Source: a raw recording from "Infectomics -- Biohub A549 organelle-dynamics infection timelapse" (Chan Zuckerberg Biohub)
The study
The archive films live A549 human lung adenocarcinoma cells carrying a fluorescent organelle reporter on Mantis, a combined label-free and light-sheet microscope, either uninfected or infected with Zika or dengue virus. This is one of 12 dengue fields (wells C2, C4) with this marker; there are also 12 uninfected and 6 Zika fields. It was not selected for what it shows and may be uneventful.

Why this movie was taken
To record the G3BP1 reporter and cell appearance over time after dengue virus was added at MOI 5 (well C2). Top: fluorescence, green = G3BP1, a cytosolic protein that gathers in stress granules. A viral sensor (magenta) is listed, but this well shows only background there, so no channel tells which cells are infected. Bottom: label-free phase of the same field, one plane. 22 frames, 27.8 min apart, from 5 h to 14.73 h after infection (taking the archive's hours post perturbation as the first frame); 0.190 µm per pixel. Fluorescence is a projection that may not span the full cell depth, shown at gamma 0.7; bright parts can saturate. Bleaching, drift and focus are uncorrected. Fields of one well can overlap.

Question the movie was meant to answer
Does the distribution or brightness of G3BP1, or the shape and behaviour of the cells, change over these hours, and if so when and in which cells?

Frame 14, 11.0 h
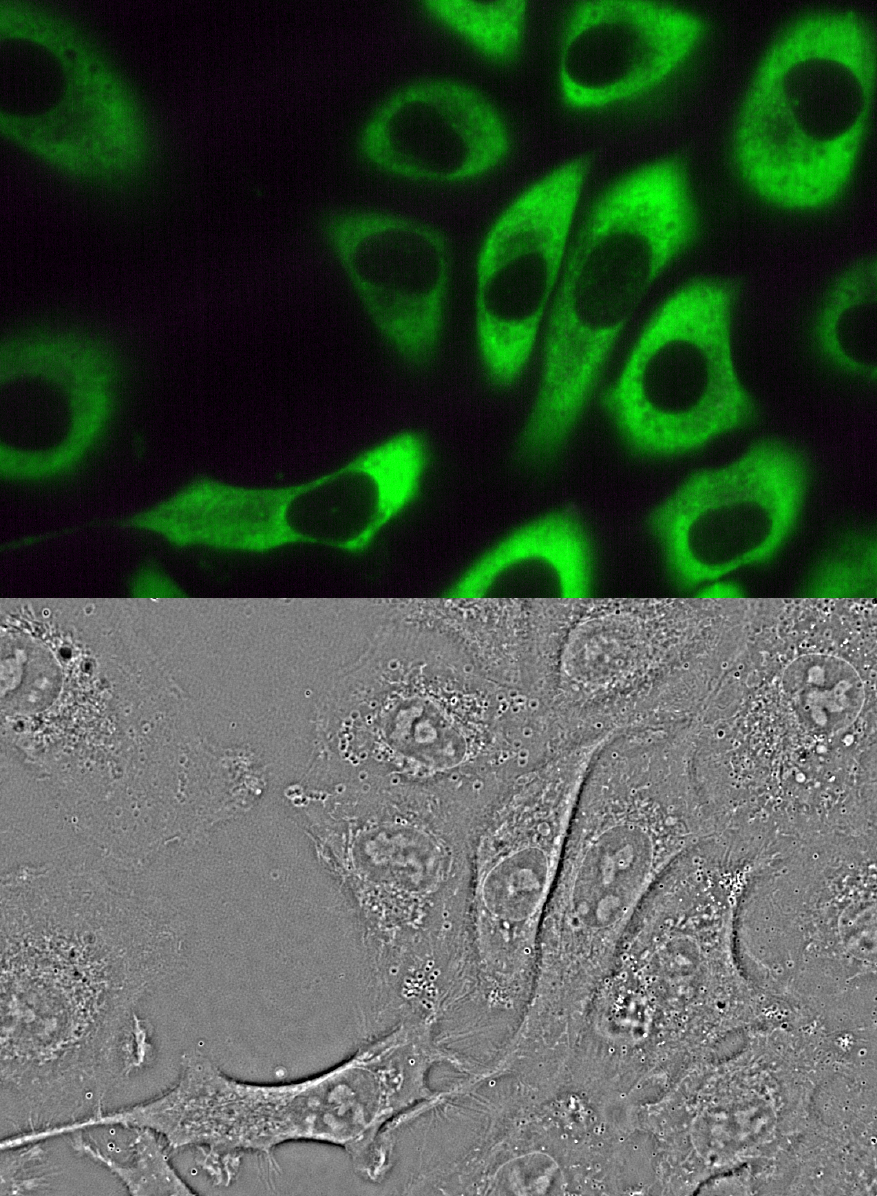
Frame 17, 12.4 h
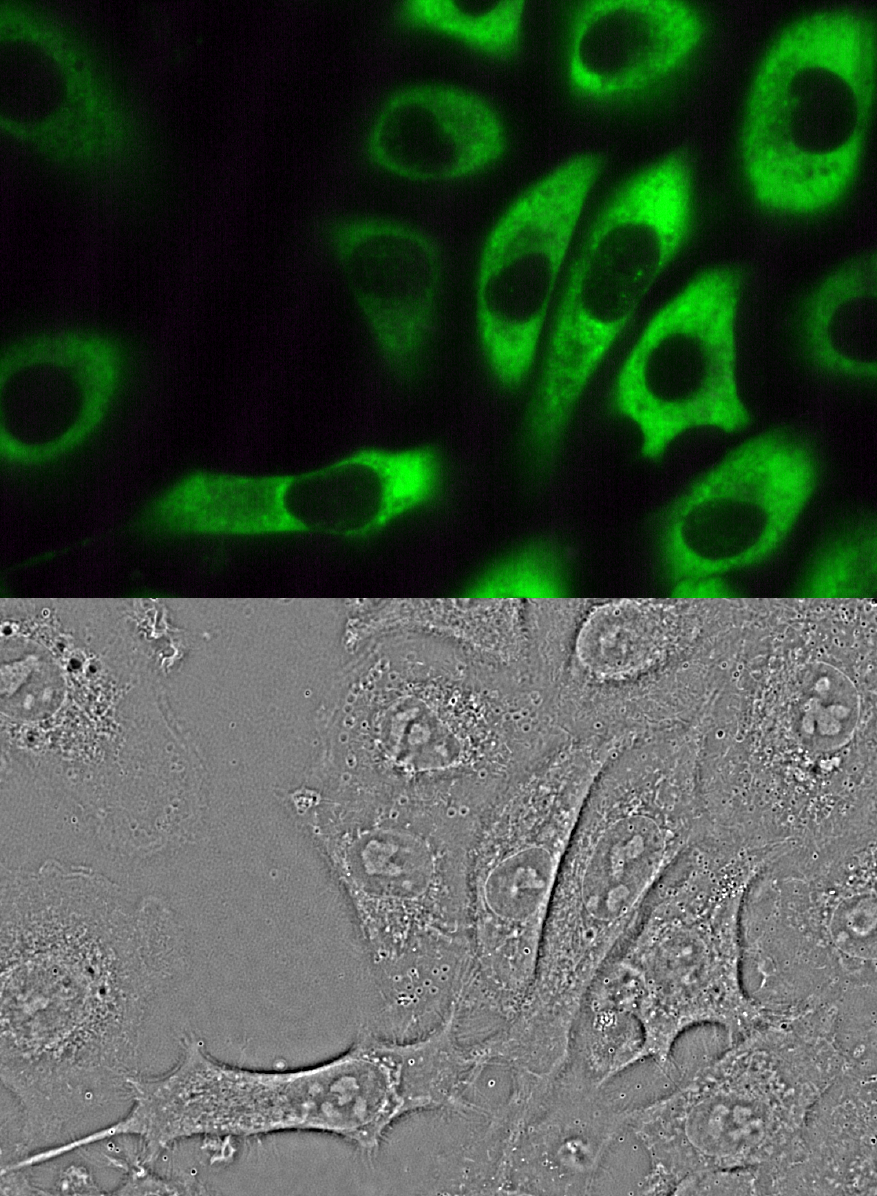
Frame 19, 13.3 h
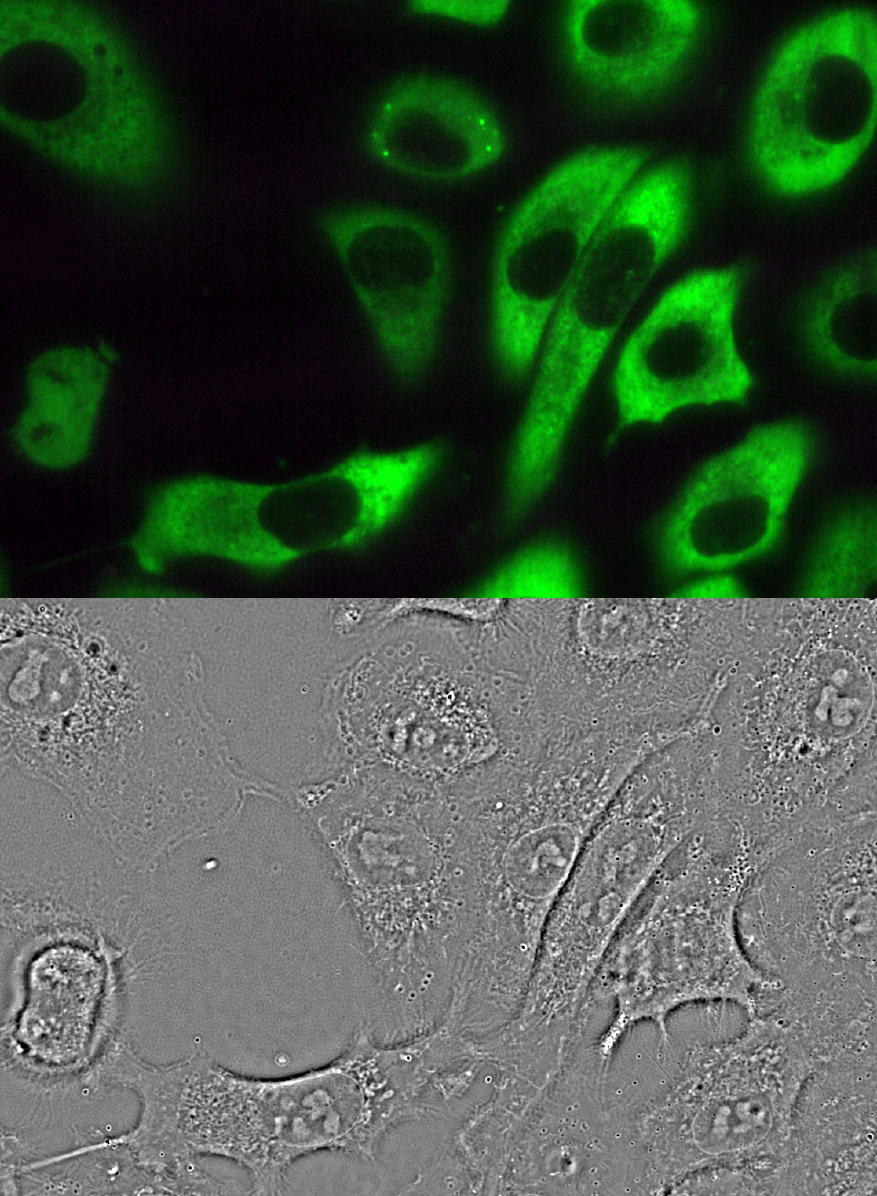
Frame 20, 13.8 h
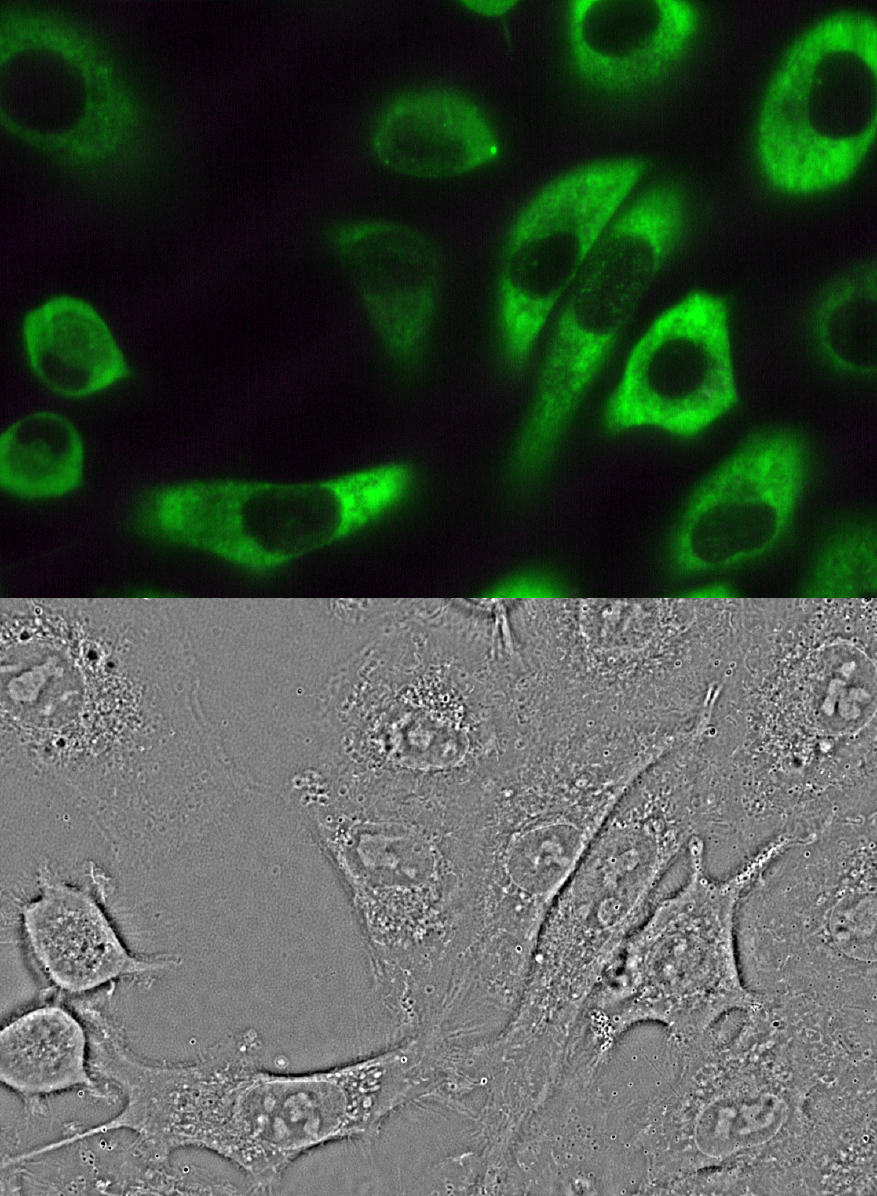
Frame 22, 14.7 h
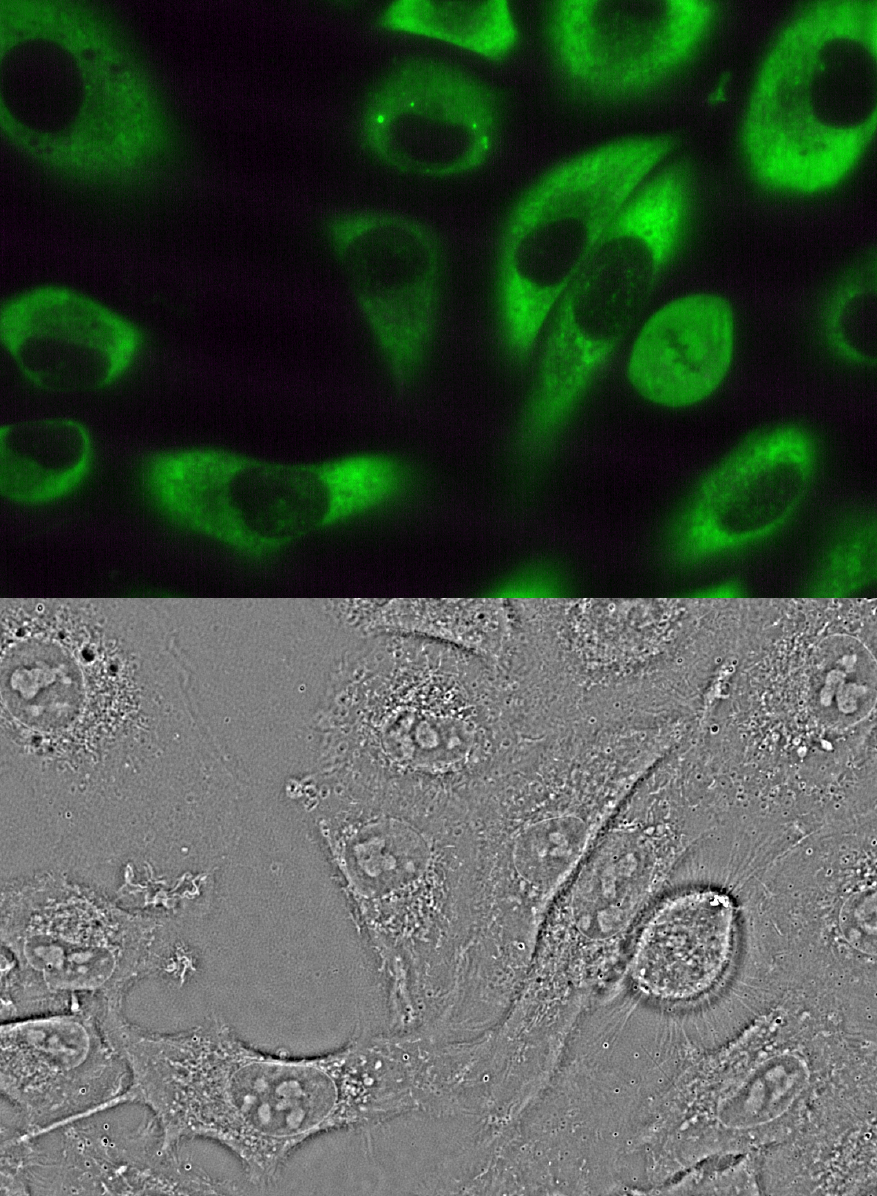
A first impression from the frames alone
A few G3BP1 granules appear within one interval, dwindle, then return in one cell. Seen: the cytosol is smooth at 12.4 h. About ten discrete spots are present at 12.9 h, about four at 13.3 h, one bright and one faint at 13.8 h, two at 14.3 h and about six at 14.7 h. Most of the reporter stays diffuse and adjacent interphase cells form no comparable set. Known: oscillating stress granules have been described in other virus-infected cells, attributed to PKR activation opposed by eIF2α dephosphorylation. Inference: this could be a weak or cycling stress response, possibly viral. The 28 min sampling and changing sampled depth cannot separate true cycling from granules moving out of the imaged slab.

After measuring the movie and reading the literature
Sudden G3BP1 granules in a few dengue-exposed cells
In a dish of lung cells given dengue virus, one cell abruptly gathers some of its G3BP1 protein into bright dots at about 13 hours and keeps some until filming ends; at least four cells in three other dengue fields also gained dots late, and none was seen to do so in the two uninfected fields checked.

Not tested, and decisive: infection of the main cell, a second granule marker, full-depth stacks and a rate per cell. The one available infection test, the sensor in well C4, came out mixed.

G3BP1 is normally spread through the cytosol and gathers into granules when translation or RNA decay is disturbed. In this dengue-exposed field one dim cell does so abruptly. Up to 12.4 h its cytosol has only mild texture; at 12.9 h about ten bright dots are present. An isolated-spot test gives 0-1 in the seventeen earlier frames, then 9, 4, 2, 5 and 3. The share of visible reporter in spots goes from at most 0.2% (frames 10-17) to 4.8%, then 1.8-3.1%, a lower bound because of saturation; phase sharpness and brightness do not step at onset. The appearance is real.

The 'return' is not shown. A bright granule is present in 5 of 5 frames after onset and the dots become fewer and larger, as merging would give. The footprint shifts meanwhile (229-329 um2). The projection may not span the cell, so granules leaving and entering the slab could produce the small count changes. It is unlikely to have produced the onset, but without a stack this is not excluded.

Late granules also appear in four cells of the three other dengue fields opened, and in none of two uninfected fields: 4 of 4 against 0 of 2 fields, p about 0.07, from only three wells. Of four cells followed, three keep dots to the end and one loses them with no return; that cell's texture changes too, so dissolution is likely but unproved. Regions were chosen by eye. Whole-field spot counts in C2_002001 are as high early as late, and its cell is edge-cut and lumpy.

In C4 the lower-left granule cell had a sensor-positive nucleus hours earlier, but only 1 of 3 clearly positive cells has granules, and the field's other granule cell was not clearly positive. The difference between dengue and uninfected fields, not the sensor, is the main reason to favour infection, at about 65%.

Mechanism is inference. Flaviviruses are reported not to inhibit G3BP1, so stress granules can form, and RNase L-dependent bodies form in dengue infection; after dsRNA these are small, G3BP1-positive and able to fuse. Sporadic, oscillating granules in dengue-infected Huh7 were already reported, as cited by the nearest paper opened, PMC5225315 (original not readable). The record reports no result.

What is left as new is small: timing and fate for five A549 cells. Full stacks from all dengue and uninfected fields would be needed for a rate.

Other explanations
1. Stress granules versus RNase L-dependent bodies (RLBs): untested. Few small round dots in A549 fit RLBs (PMC7008361), but G3BP1 marks both; roughly even odds, a guess.
2. True cycling: 0 of 4 followed cells show loss then return. One (C2_000000) loses its dots between frames 18 and 19 with the nuclear outline still clear, but its cytosol texture also turns smoother and the cell looks smaller and dimmer at frame 22, so a depth change could explain it. About 10% for the main cell.
3. Slab or depth change: about 40% as a contributor to the later count changes; merging is equally good. As the sole cause of the onset about 5%: the nucleus looks alike before and after and the footprint changes little (245 to 264 um2), but without a stack it is not excluded.
4. Stress not caused by infection, or bystander granules (phototoxicity, medium, paracrine as in PMC8976915): about 30%. Four onsets bunched at frames 15-18 in three movies could reflect a shared event; two uninfected fields of one well did not respond, which is weak evidence against.
5. Noise, debris or sensor bleed-through: about 3%; dots recur inside one cell for five frames and this well shows no sensor signal.

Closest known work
Nearest opened: PMC5225315 (passages). It reports no SGs in fixed DENV-infected Huh7 and cites its group's earlier finding of 'few sporadically oscillating SGs' in such cells. Same: rare, sporadic granules with dengue. Differs: Huh7; its main result, suppression of SGs, fits most cells here having none. Left as new: only a live time course in A549 for a handful of cells.
PMC3873964 (Ruggieri 2012; tried, not in the open collection): the original oscillation claim, known here only through PMC5225315.
PMC11234502 (review, passages): flaviviruses do not inhibit G3BP1, PKR activation leads to SGs, and RLBs form with dengue, Zika and West Nile. Differs: no single-cell time course in the passages read.
PMC7008361 (passages): G3BP1-positive, small, fusing RLBs imaged live after dsRNA; A549 the main line. Differs: poly(I:C), not virus.
PMC8976915 (passages): bystander granules within 10-20 min; states RLBs form over 1-2 h and are preceded by SGs.
PMC8177694 (passages): RNase L response varies among cells, dengue and influenza.
PMC13336449 (passages): sfRNA and RLBs in Zika/DENV infection, A549 used.
PMC6613768, PMC4081823: abstracts only.

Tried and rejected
A first spot detector was swamped by cell-edge peaks and showed no difference between fields (its first version printed nothing). It was replaced by an isolated-peak ring test that picks up the visible granules. At that test's looser threshold whole-field counts overlap between dengue and uninfected fields, and even the bright-spot counts of C2_002001 do not rise above its early frames, so the case rests on single-cell regions chosen by eye after viewing, not blind. A cluster flag in uninfected B1_000000 (frames 3, 7, 12, 21) was a thin border cell with faint long-lived specks, peak excess at most 0.29 against 0.60 or more in the main cell. Phase focus and exposure steps at onset were tested and not found. The sensor as proof of infection-linkage was tried and came out mixed.

